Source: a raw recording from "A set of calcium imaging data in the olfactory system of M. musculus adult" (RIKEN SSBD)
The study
In vivo two-photon GCaMP imaging of the adult mouse olfactory system (sensory neurons, their axon terminals in glomeruli, and mitral/tufted cells), comparing activity during nasal airflow and during odors at several dilutions.

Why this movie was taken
It is one of a series pairing guaiacol 1:1000 or acetophenone 1:100 with periodic airflow (one artificial sniff per 0.6 s) or continuous airflow. This one is guaiacol with continuous airflow; the odor itself may be pulsed. Odor, airflow and the imaged structure (mitral/tufted dendrites in glomeruli) are inferred from labels; the GCaMP variant is not recorded. Both panels show the same 509 x 24 µm strip, 0.66 µm per pixel. Top: gray fluorescence, fixed contrast, lightly smoothed. Bottom: dF/F against the mean of 47-52 s, blurred by 4 µm: black no change, red +30%, yellow +80%, white +150% or more, blue -25%, cyan -50%. There are 207 frames, 0.106 s apart, each the mean of 3 scans, covering 47.0-68.8 s of a 76 s recording. Stimulus times are not recorded; odor onset near 54 s is inferred from sampled trials of the series. Motion, bleaching and detector offset are uncorrected.

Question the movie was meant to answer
Does fluorescence along the strip change around the odor period under continuous airflow, and if so where, when and in which direction?

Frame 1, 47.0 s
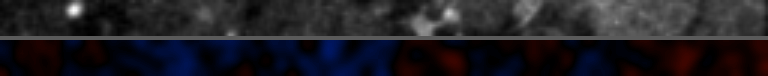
This strip most likely crosses the glomerular layer of the olfactory bulb, where mitral and tufted cells extend apical dendrite tufts into glomeruli. Each glomerulus collects axons from sensory neurons expressing one receptor type. Those axons release glutamate onto the tufts, while periglomerular and other local interneurons inhibit both sides of the synapse. GCaMP brightens as calcium enters active dendrites, so it reports spiking and synaptic drive indirectly and with a lag.

Sniffing normally delivers odor in pulses. Many sensory neurons also respond to airflow pressure itself, so in other work airflow alone can pace the bulb. Continuous flow removes that rhythm, and the experiment asks whether guaiacol then excites, suppresses or spares particular glomeruli.

At present the tissue appears to be at rest before odor. Resting fluorescence is uneven: a few compact bright profiles, probably small somata or dendrites cut in cross-section, stand out from dim neuropil, and a broad, finely textured zone toward one end may be glomerular tuft. Deviations from baseline are weak, patchy and of both signs, with no glomerulus-sized domain clearly active. This frame belongs to the baseline window, so these patches probably reflect spontaneous activity, noise or slight tissue movement; one frame cannot separate them.

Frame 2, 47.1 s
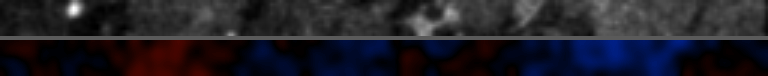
The tissue still shows no sustained response: the weak baseline pattern has largely rearranged within one 0.1 s step. The textured zone that may be glomerular tuft goes from near its mean to about 8% below it, while dim neuropil nearer the opposite end goes from about 4% below to 5% above.

These are probably small, independent fluctuations in ongoing glomerular activity, with some noise. The dip fills the textured zone and largely stops at its edges, as calcium shared by dendrites in one glomerulus would. In a repeat trial of this strip, the two territories also fluctuate independently, so a tilt of the bulb is not needed to explain their opposite signs. A fall this quick needs a fast indicator and some ongoing activity to lose; in other work the fastest GCaMPs lose half their signal in 0.14-0.2 s in fly neurons (PMC10060165). The bright compact profiles keep their places, arguing against sideways movement, though a small depth shift is not excluded. For now, changes of this size set the floor that any guaiacol response must exceed and outlast.

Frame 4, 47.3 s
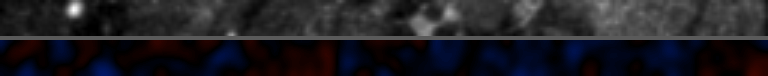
The possible tuft zone and the dim neuropil toward the opposite end have both relaxed toward their means, so neither has begun a sustained response. Most of the tuft zone's dip was gone within about 0.1 s and the zone now sits only about 2% below its mean, while the neuropil's small excess has broken into weak patches of both signs.

This fits brief pauses and bursts in spontaneous activity, because GCaMP can brighten quickly when calcium re-enters. A fall and recovery within about 0.2 s is short for odor-evoked inhibition, and changes of a few percent are close to noise. A small depth shift from pulse or breathing remains possible, but two opposite changes seen once do not show it. The bright, probably somatic profiles keep their positions and show no clear flare, giving no sign of strong firing in those cells.

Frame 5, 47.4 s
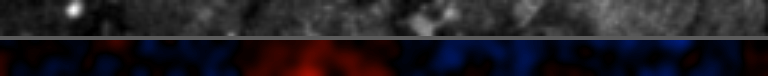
A stretch of dim neuropil near the middle of the strip, about 100 µm wide, may be starting a small spontaneous calcium event. It rises within one 0.1 s step from near its mean to about 7% above it on average, and 10-15% across the strongest 40 µm or so. The stretch is about the width of a mouse glomerulus, so a tuft may lie here as well as in, or instead of, the textured zone.

A fast, one-signed, local rise suits calcium entering many dendrites together. In other work, external tufted cells burst spontaneously and rhythmically (PMC5776129) and can synchronise within a glomerulus, so such a burst is a reasonable guess, well before the inferred odor onset. A local depth shift could also do this, and the textured zone stays slightly below its mean. A calcium event should decay over several frames; a shift could reverse in the next. The bright, probably somatic profiles show no matching flare.

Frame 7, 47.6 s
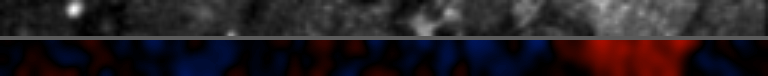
The textured tuft zone has probably begun its own spontaneous calcium event, while the one in the middle stretch has faded. The zone goes from about 3% below its mean to 3% above within about 0.1 s, then to roughly 14% above by the next step, locally 17%. Its texture brightens too, and the rise largely stops at the dark gap on its outer side, leaving the tissue beyond near its mean. A change confined by an anatomical border suits dendrites sharing one glomerulus better than whole-bulb movement.

The middle stretch roughly halved, then returned to its mean, within about 0.2 s. That is fast for many GCaMPs, so a brief burst fits best with a fast variant, and local movement or noise remains possible at this size. Two separate regions peaking in turn suggest two glomeruli bursting independently, perhaps through their own external tufted cells. A baseline mean that includes such bursts would also make quiet intervals look negative.

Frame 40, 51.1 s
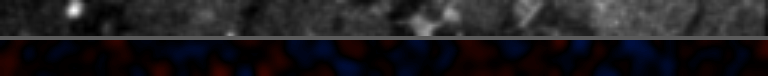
The tissue is back near baseline, so the textured zone's rise at 47.6 s was a transient and not the start of a lasting response. It collapsed from about 14% to 3% above its mean within one 0.1 s step, dipped to about 12% below by 48.1 s, and rose again to about 10% above at 48.7-48.8 s in much the same territory. Recurrence inside the same borders makes noise less likely and suits a spontaneously active glomerulus. So quick a fall requires a fast indicator; local movement remains possible.

The middle stretch probably had a second, weak event at about 50.6 s. It averaged about 6% above its mean, with patches near 10-12%, and was largely gone 0.1-0.2 s later, while the textured zone stayed near its mean.

The bright, probably somatic profiles show no lasting change. Any guaiacol response must therefore outlast or exceed these brief baseline events.

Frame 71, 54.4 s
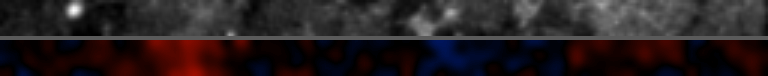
The glomeruli are still only spontaneously active, and none has begun a clear guaiacol response. The textured zone had its largest baseline event so far at 52.3-52.4 s, when it rose to about 13-16% above its mean inside the same borders and was back within about 0.2 s, with weaker echoes at 52.7 and 53.5 s.

A stretch of dim neuropil between the bright round profile and the middle stretch is rising now. It climbs within one 0.1 s step from its mean to about 9% above, locally about 15%. A fast, local rise suits shared excitation within one glomerulus, and this one falls just after the inferred odor onset. Yet the same neuropil reached about 10% at 53.6 s, and a repeat trial of the strip shows no such rise before odor, so another spontaneous event is more likely than an early odor response.

The middle stretch drifts only 3-4% above its mean from about 54.0 to 54.2 s, too little to separate from noise. The bright, probably somatic profiles show no flare.

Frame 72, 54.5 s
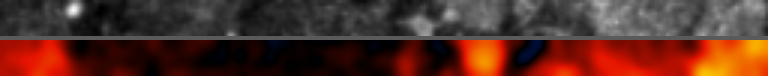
Several separate territories have brightened together, probably the first convincing guaiacol response. Within one 0.1 s step, the textured tuft zone climbs to roughly 15-30% above its mean, and the tissue beyond its outer gap to about 40-65%. A compact domain about 30 µm wide, just past the bright branched profile, reaches about 50-60%, and the end of the strip beyond the bright round profile about 30%. The strongest rises clearly exceed the baseline events. Faint strands in the outermost tissue brighten in place, favouring calcium entry over sideways movement, though a depth shift is not excluded until the rise persists.

Such synchrony suits odor-driven sensory axons releasing glutamate onto tufts of several glomeruli; independent spontaneous bursts would rarely coincide. The response is selective: the dim middle neuropil stays near its mean, and the wedge-shaped profile between the compact domain and the textured zone dips by about 5%, too little to call inhibition. The neuropil beside the round profile has already fallen from about 9% to 3%, so its rise at 54.4 s did not grow into a response.

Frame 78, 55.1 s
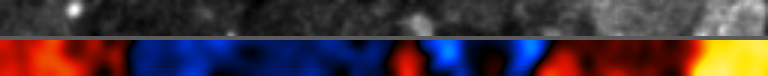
Guaiacol drives a strong first bout of excitation here, and its calcium then drains at different rates in different glomeruli. At 54.6-54.7 s the far end and compact domain reach about 110% above their means and the textured tuft zone about 130-140%, while the outermost tissue reaches about 150% or more, the limit of the measurement. The middle stretch joins at about 30-35%, so its apparent sparing at 54.5 s was only a lag or weaker drive.

From 54.8 s the responses decay within anatomical borders, favouring calcium over movement. By 55.1 s the compact domain is at baseline and the textured zone near 10%, while the outermost tissue still holds about 90%. Such quick decay implies a fast indicator.

Neuropil beside the round profile sinks from 54.7 s to about 12% below its mean, the middle stretch follows by 55.0 s, and parts of the branched and wedge-shaped profiles flanking the compact domain fall to about -35%. The bulb does not shift sideways, and in acetophenone trials of this strip these flanking profiles brighten instead, so interneuron-mediated inhibition of ongoing firing explains the dips better than loss of focus, which a single trial cannot wholly exclude.

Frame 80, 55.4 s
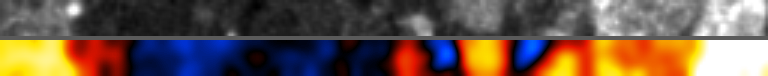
Guaiacol-responsive glomeruli are excited a second time, so the fall to 55.1 s was a trough between two bouts. The outermost tissue leads: it had never fully drained, and it is back at 150% or more by 55.3 s. By 55.4 s the compact domain climbs from its mean to about 65-75%, the textured tuft zone from about 10% to 50%, and the far end from about 30% to 100%. The same territories rising within the same borders suits renewed shared drive onto their tufts. The textured zone regains less than half its first peak, perhaps because depressed transmission or recruited inhibition now opposes the drive.

The second rise starts about 0.7 s after the first. Pulsed odor, the animal's own breathing or recurrent inhibition could each impose that gap; two bouts cannot tell them apart.

The neuropil beside the round profile stays about 12% below its mean, and the middle stretch near -4%. The profiles flanking the compact domain ease from about -35% to -25% as their neighbours rise, perhaps through weak drive of their own or light from the adjoining tuft, but stay suppressed.

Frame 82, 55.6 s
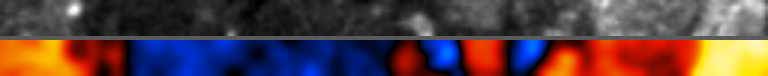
The second bout has peaked and is now falling in every excited glomerulus at once, which suggests that the drive they share has weakened. The tufts hold near their peak until 55.5 s, then drop mostly within one 0.1 s step: the compact domain from about 60% to 30% above its mean, the textured zone from about 53% to 25%, and the far end from about 88% to 59%. The outermost tissue falls from near 150% to about 110%, again keeping the most calcium. Halving in 0.1 s is fast even for a quick indicator, but the domains keep their borders and the tissue does not shift sideways, so brief excitation read by a fast GCaMP explains it without movement.

The middle stretch sinks slightly, to about 10% below its mean, and its last weakly positive patches disappear by 55.5 s. Perhaps a small excitation has faded to expose continuing suppression. The cores of the profiles flanking the compact domain deepen slightly, from about -25% to -30%, as that domain falls. Their dip is therefore not the mirror image of its calcium, as a simple trade of light between neighbours would be; sustained inhibition with a little excitation riding on it fits better.

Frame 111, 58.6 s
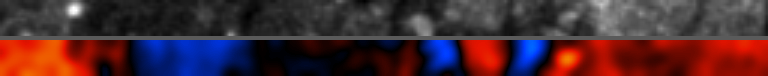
Guaiacol-responsive glomeruli are being driven rhythmically, with a surge about every 0.6 s from 56.0 s onward. The latest starts from a trough at 58.1 s: the outermost tissue and the compact domain reach about 110% and 95-100% above their means by 58.3 s. The textured tuft zone lags about 0.1 s, peaking near 70% at 58.4 s, and all are falling by 58.6 s. Different peak times suit calcium under shared, differently timed input better than one rigid movement. The period matches the artificial sniff used elsewhere in this series, yet this tissue showed no such rhythm before odor. Pulsed odor carried in steady airflow is therefore the simplest pacemaker; breathing or local circuits are less likely.

The outermost tissue alone is clearly losing strength, its peaks falling from 150% or more to 110% and its troughs to about 20%, while the compact domain holds at 90-95%. Local adaptation fits this better than a fading stimulus. The middle stretch has returned near baseline. Neuropil beside the round profile stays about 13% below its mean throughout the cycle, fitting tonic inhibition. The flanking profiles instead ease from about -25% to between -10 and -20% with each surge.

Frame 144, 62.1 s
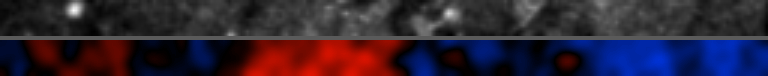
The guaiacol drive has ended, and the balance across the glomeruli has reversed. The rhythm continued to a last surge at 60.1-60.2 s. By 60.8 s the textured tuft zone was about 17% and the outermost tissue about 12% below their means, instead of stopping at baseline; both remain 10-20% below at 61.5-62.1 s. The compact domain is about 8% below, the far end at its mean, and none surges again. Adaptation or lingering inhibition could push firing below its spontaneous rate. A small round profile beside the textured zone, probably a soma, drained more slowly than the tufts.

The middle stretch rose as its neighbours fell, from about 8% to 24% above its mean between 60.7 and 61.0 s, and holds near 20-25%. In other work about 2% of responding glomerular regions show odor-offset responses (PMC3578271). An offset response or release from inhibition could sustain this calcium. Acetophenone trials leave the same stretch below its mean, which argues against a simple focus change.

Neuropil beside the round profile and the flanking branched and wedge-shaped profiles returned to near baseline by about 61.5 s. Recovery just as the drive stops suits inhibition ending with it.

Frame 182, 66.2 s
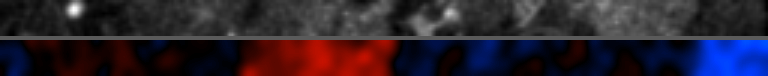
The glomeruli are leaving the post-odor state at different rates, so the reversal I described at 62.1 s was not one shared suppression. The textured tuft zone fluctuates roughly 5-15% below its mean until 65.8 s, then returns close to baseline, mostly within one 0.1 s step. Resumed spontaneous firing could do this, though a recovery this recent may not last. The outermost tissue has instead sunk steadily, from about 14% to 23% below its mean, with a sharp border at the dark gap.

The outermost tissue had the strongest guaiacol response, so adapted sensory input, afterhyperpolarisation or lingering inhibition could be holding its firing down. The middle stretch has eased from about 21% to 11-18% above its mean. With a fast indicator, an excess lasting four seconds suggests continuing but waning calcium entry rather than slow decay of the odor response. Opposite signs argue against bleaching as the sole cause. A lasting focus change is also unlikely, because the tissue keeps its fine structure and a repeat trial leaves the same pattern. No odor-like surge appears.

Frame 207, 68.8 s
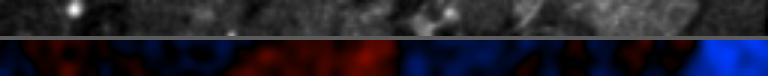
The glomeruli are still settling after guaiacol, and the outermost tissue remains furthest from its pre-odor state. It stays about 20-24% below its mean throughout 68.2-68.8 s, bounded by the dark gap, although the rapid decays during odor show that its calcium signal can change quickly. That steadiness suits prolonged loss of spontaneous firing after the strongest response, through adapted input or inhibition. Bleaching or a focus change is less likely, because a repeat guaiacol trial leaves the same deficit while acetophenone leaves the deepest one in the textured zone instead.

The middle stretch has eased from about 15% to roughly 7-10% above its mean, with small flicker. Its late excess is therefore fading, probably as local excitation or release from inhibition wanes. The textured tuft zone dips about 10% near 68.4-68.6 s and returns near baseline by 68.7 s, so its return at 66.2 s was a fluctuation rather than secure recovery. None of the guaiacol-responsive glomeruli surges rhythmically now, which ties those large surges to the odor period rather than to continuous airflow alone.

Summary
Guaiacol probably drives sensory axons to excite mitral and tufted tufts in selected glomeruli, while local interneurons shape the response. GCaMP reports the resulting dendritic calcium. From 47 to 54.4 s, tissue showed only brief events of about 15% or less, each confined to one territory, such as the textured zone's at 47.6 and 52.4 s. From 54.5 s the textured zone, compact domain, outermost tissue and far end brightened together, reaching about 110% to over 150% by 54.7 s. They then surged ten times in all, about every 0.6 s, until about 60.5 s. Only the outermost tissue weakened steadily, from 150% or more to about 86%; after its first two bouts the compact domain held near 90%, which favours local adaptation over a fading stimulus. At odor end the outermost tissue dropped below baseline and sank to about -22%, while the middle stretch rose to 20-25% and faded to about 7% by 68.8 s. The rhythm matches the series' sniff interval, and under continuous airflow it is absent before and after odor, so pulsed odor is the simplest pacemaker.

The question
Fluorescence clearly changes around the odor period. The outermost tissue, textured zone, compact domain and far end increase rhythmically from 54.5 to about 60.5 s. Neuropil beside the round profile falls about 13% and holds there. Parts of the branched and wedge-shaped profiles flanking the compact domain fall up to 35%, easing slightly with each surge. Both recover within about 1 s of odor end, and a repeat guaiacol trial shows the same decreases. The flanking profiles brighten with acetophenone, so inhibition explains their dips better than focus. After odor, outermost tissue is reduced and the middle stretch raised. The movie answers where, when and in which direction well for excitation, and reasonably for suppression once the repeat is counted. Stimulus times are unrecorded and no odor-free trial was examined, so the odor's pulsing is inferred.

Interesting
1. The excited glomeruli cycle about every 0.6 s in a fixed order, the outermost tissue leading the compact domain by about 40 ms and the textured zone by about 90 ms, in this trial and its repeat. Pulsed odor could entrain glomeruli without pulsed airflow, each with its own delay. I am confident of the rhythm and order, less of its source; record odor concentration, nasal pressure and breathing, then vary pulse rate.

2. The outermost tissue adapts during odor, undershoots at its end and sinks for about 4-5 s more. Adapted sensory input, inhibition or afterhyperpolarisation could reduce firing. In other work, repeated odor weakened bulb output while sensory input stayed relatively stable (PMC8474650), so the adaptation could arise within the bulb. The neural origin is likely, since acetophenone leaves its deepest deficit in the textured zone instead; image axon terminals and tufts together and block GABA receptors locally.

3. The middle stretch responds only briefly at onset, then rises after odor while its neighbours fall. The repeat reproduces this, but acetophenone drives the stretch strongly and leaves it about 25% below baseline. Periodic airflow alone also modulates it before odor. It could be released from lateral inhibition of its airflow-driven or spontaneous firing, or have its own off-response. I am confident of the rise, less of its cause; silence local interneurons and vary odor duration.

